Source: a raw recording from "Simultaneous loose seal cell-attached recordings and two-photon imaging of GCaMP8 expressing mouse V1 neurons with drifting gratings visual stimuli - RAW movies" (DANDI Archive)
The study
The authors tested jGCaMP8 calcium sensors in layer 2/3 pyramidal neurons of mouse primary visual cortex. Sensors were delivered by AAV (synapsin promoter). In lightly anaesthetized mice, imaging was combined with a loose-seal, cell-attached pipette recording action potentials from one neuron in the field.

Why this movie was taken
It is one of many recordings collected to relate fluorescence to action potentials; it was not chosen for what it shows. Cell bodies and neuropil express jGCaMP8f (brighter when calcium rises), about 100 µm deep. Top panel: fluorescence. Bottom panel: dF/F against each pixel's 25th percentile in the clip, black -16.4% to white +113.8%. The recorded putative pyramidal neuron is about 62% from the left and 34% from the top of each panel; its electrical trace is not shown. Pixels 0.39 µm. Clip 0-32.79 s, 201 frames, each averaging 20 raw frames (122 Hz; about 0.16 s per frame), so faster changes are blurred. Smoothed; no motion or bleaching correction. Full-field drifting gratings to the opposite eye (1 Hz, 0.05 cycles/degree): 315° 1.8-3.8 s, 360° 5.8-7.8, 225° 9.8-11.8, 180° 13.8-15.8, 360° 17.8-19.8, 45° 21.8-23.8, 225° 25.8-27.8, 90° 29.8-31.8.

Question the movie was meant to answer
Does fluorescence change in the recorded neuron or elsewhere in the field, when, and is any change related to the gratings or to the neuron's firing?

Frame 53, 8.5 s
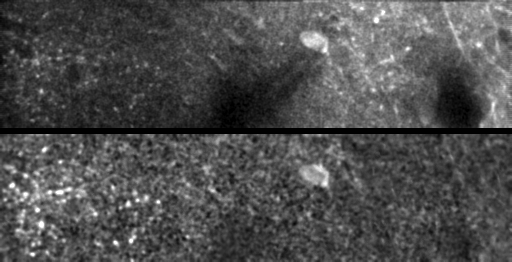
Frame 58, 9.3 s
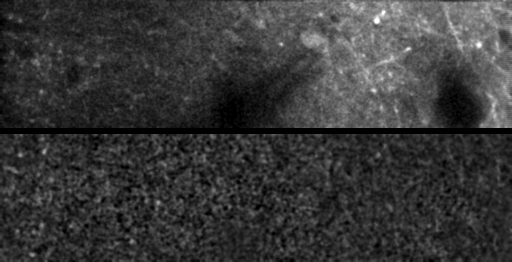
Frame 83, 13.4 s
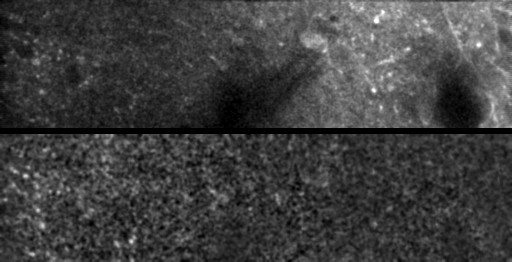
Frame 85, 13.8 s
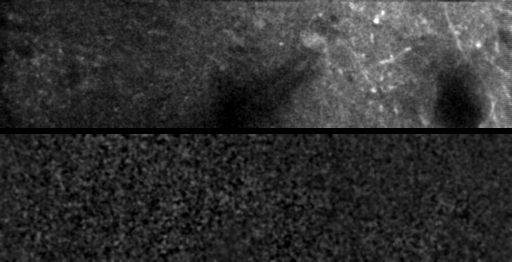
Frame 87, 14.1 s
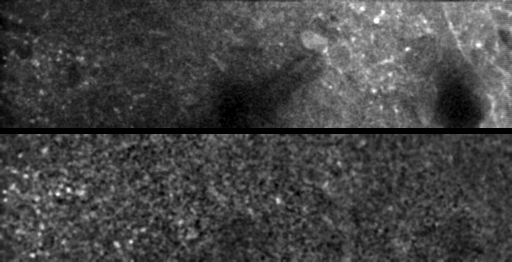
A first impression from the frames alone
All three offset bursts follow gratings of one orientation axis. Seen: spike groups at 8.0, 16.0 and 19.8 s begin within about 0.2 s after offset of the 360°, 180° and 360° gratings, with somatic rises of about 36%, 32% and 53%. Those are the only three gratings on the 0/180° axis. None of the other five offsets starts such a burst; the spikes around 27.8 s began before offset. Earlier notes pooled all offsets and called the alignment possible chance. Inference: the cell may have an orientation-selective offset (or on-off) response, with spontaneous network states on top. If the three bursts fell on offsets at random, hitting exactly this axis would be a 1 in 56 outcome. The pattern was picked after seeing the data, so it is only a hypothesis. Neuropil rises at these offsets too, so a tuned local population is another possibility.

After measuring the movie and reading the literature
Neuron bursts near three same-axis grating ends, unproven
In one half-minute clip a single visual-cortex neuron fired bursts near the end of 3 of 8 gratings, all three on one axis, but one burst came at or before the grating ended and a fourth, off-axis burst began just before another ending, so tuning cannot be told from coincidence.

The deciding test, the remaining trials of this cell, could not be run: this clip holds 8 of about 40. What is seen is 1 cell bursting at 3 of 3 0/180° grating ends. Fluorescence steps up to 37, 34 and 52% within single frames, with listed spikes at 8.0, 16.0 and 19.8 s. Drift is at most 0.2 px, and the steps survive subtraction of the surrounding ring. Averaging 20 frames blurs timing but cannot create electrically recorded spikes; excerpting 8 trials can create apparent tuning.

The pattern is less clean than stated. Sub-frame fits put the bursts about 0.2, 0.2 and -0.1 to 0 s from offset, good to about 0.1 s. The third is earlier than retina-to-cortex delay allows (established knowledge). The excluded 225° burst began about 0.1 s before its offset, almost the same relation. The preceding 17.7 s burst also begins just before its grating appears.

The field is not quiet at these moments. Neuropil rises at all three, and the soma correlates about 0.7 with most of it in frames 1-130. There are 25 such events in 33 s, and 14 of 18 soma events fall within a frame of one. A burst occurs in a blank at 0.7-1.1 s. Left-field neuropil rises at the 45°, second 225° and 90° offsets too, and is not axis-biased (10/56), though the ring beside the cell is (2/56) and onset rises are (1/56 to 2/56).

Several results go against coincidence. The three axis offsets give the three largest soma steps of eight, before and after ring subtraction (1/56). Other network events carry a smaller median soma step (7.7 against 35.9 points; p=0.08, or 0.010 with axis onsets added). The soma stays silent at 45° and 90° offsets. The cell also fires near all three axis onsets, as an on-off cell would. Yet its largest count during any grating, 13 spikes, is to 225°. Spike-count relabelling gives p=0.036 for this axis and 0.071 for any axis, none corrected for choosing event, window and axis afterwards.

In five other cells 0 of 9 0/180° offsets start a burst, three of them in silent cells; one (836) has a single spike at offset and a field rise. None is this cell, so this neither repeats nor refutes it.

The source-paper passages read analyse responses during gratings, not offsets. Nearest is PMC8655498, orientation-linked V1 responses to gratings that stop. I put network events plus coincidence at about 55% and a tuned on-off cell at about 35%; cause is untested, and the claim covers this cell in this clip only.

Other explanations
1. Axis-tuned on/off (transient) response of this one cell, riding on network events (about 35%). For: bursts near onset and offset of 3 of 3 axis gratings; soma steps survive neuropil subtraction; soma stays silent at 45° and 90° offsets although neuropil rises there. Against: burst 3 is at or before offset and its on-burst before onset; 13 spikes in the second 225° grating, the most for any grating; during-grating counts not axis-tuned (p=0.41); onset tuning weakens after regressing out the ring (7/56).

2. Axis-tuned local population (about 7%). For: onset rises are larger on the axis (right 1/56, left 2/56, ring 1/56), and the ring next to the cell is also axis-biased at offset (2/56). Against: ring can contain the cell's own light, and offset rises farther away are not axis-biased (left 10/56, right 8/56).

3. Stimulus-marker error on the third trial (about 3%). Its on and off bursts are both ~0.2-0.3 s earlier than in the other two. Against: Methods say stimuli were synchronised by frame pulses. Not testable here.

4. Imaging or processing artefact: excluded for the bursts themselves, since spikes were recorded electrically. Averaging 20 frames cannot create them but limits onset to one 0.16 s frame. Excerpting can create the apparent tuning: 4,020 of 19,520 raw frames, 8 trials.

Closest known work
Nearest: PMC8655498 (opened in passages). Same: mouse V1 units respond when drifting gratings unexpectedly stop, and the preferred perturbation orientation often matches the preferred visual orientation. Differs: the grating freezes rather than giving way to grey, responses are enhanced by running, hundreds of units.

PMC4537103 (opened in passages). Same: mouse V1 L2/3, cell-attached spikes, orientation-selective post-stimulus activity; mentions the "well-known OFF response". Differs: awake, 17-50 ms flashes, late response at 0.4-2 s, no evident late LFP response for flashes over 200 ms, so it does not explain bursts 0-0.2 s after a 2 s grating.

PMC3504086 (opened in passages). Same: isoflurane, V1 sensory and spontaneous bursts; a long second component not coupled to offset. Differs: deep anaesthesia, LFP and multiunit.

PMC3704866 (not opened; abstract). Up/Down states in anaesthetised rat visual cortex.

Left as new: nothing established; at most one cell's possible axis-tuned on-off firing to 2 s gratings.

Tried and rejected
- Drift or brightness artefact: rejected.
- Soma rise is only neuropil contamination: rejected; steps survive 0.8 x ring subtraction.
- General offset effect pooled over all 8 offsets: soma p=0.07, left/right neuropil p=0.12-0.15; not established.
- Offset-locked field mean in the other five movies: 1 of 5 (836) positive at p=0.04, uncorrected.
- Whole 2 s blank gives axis p=0.018, first 0.6 s of stimulus p=0.036; they favour tuning but partly reuse the same bursts and the same labels, so they are not independent support.
- 1 in 56 is correct for one pre-named axis; 45/225° also has three trials, so 2 in 56 is fairer. Admitting the 27.7 s burst gives three axis trials among four hits, 5 in 70 (0.07; arithmetic).
- Sub-frame fits for 21.9 s and 27.7 s did not constrain onset and were not used. Spikes within clusters were spread evenly.

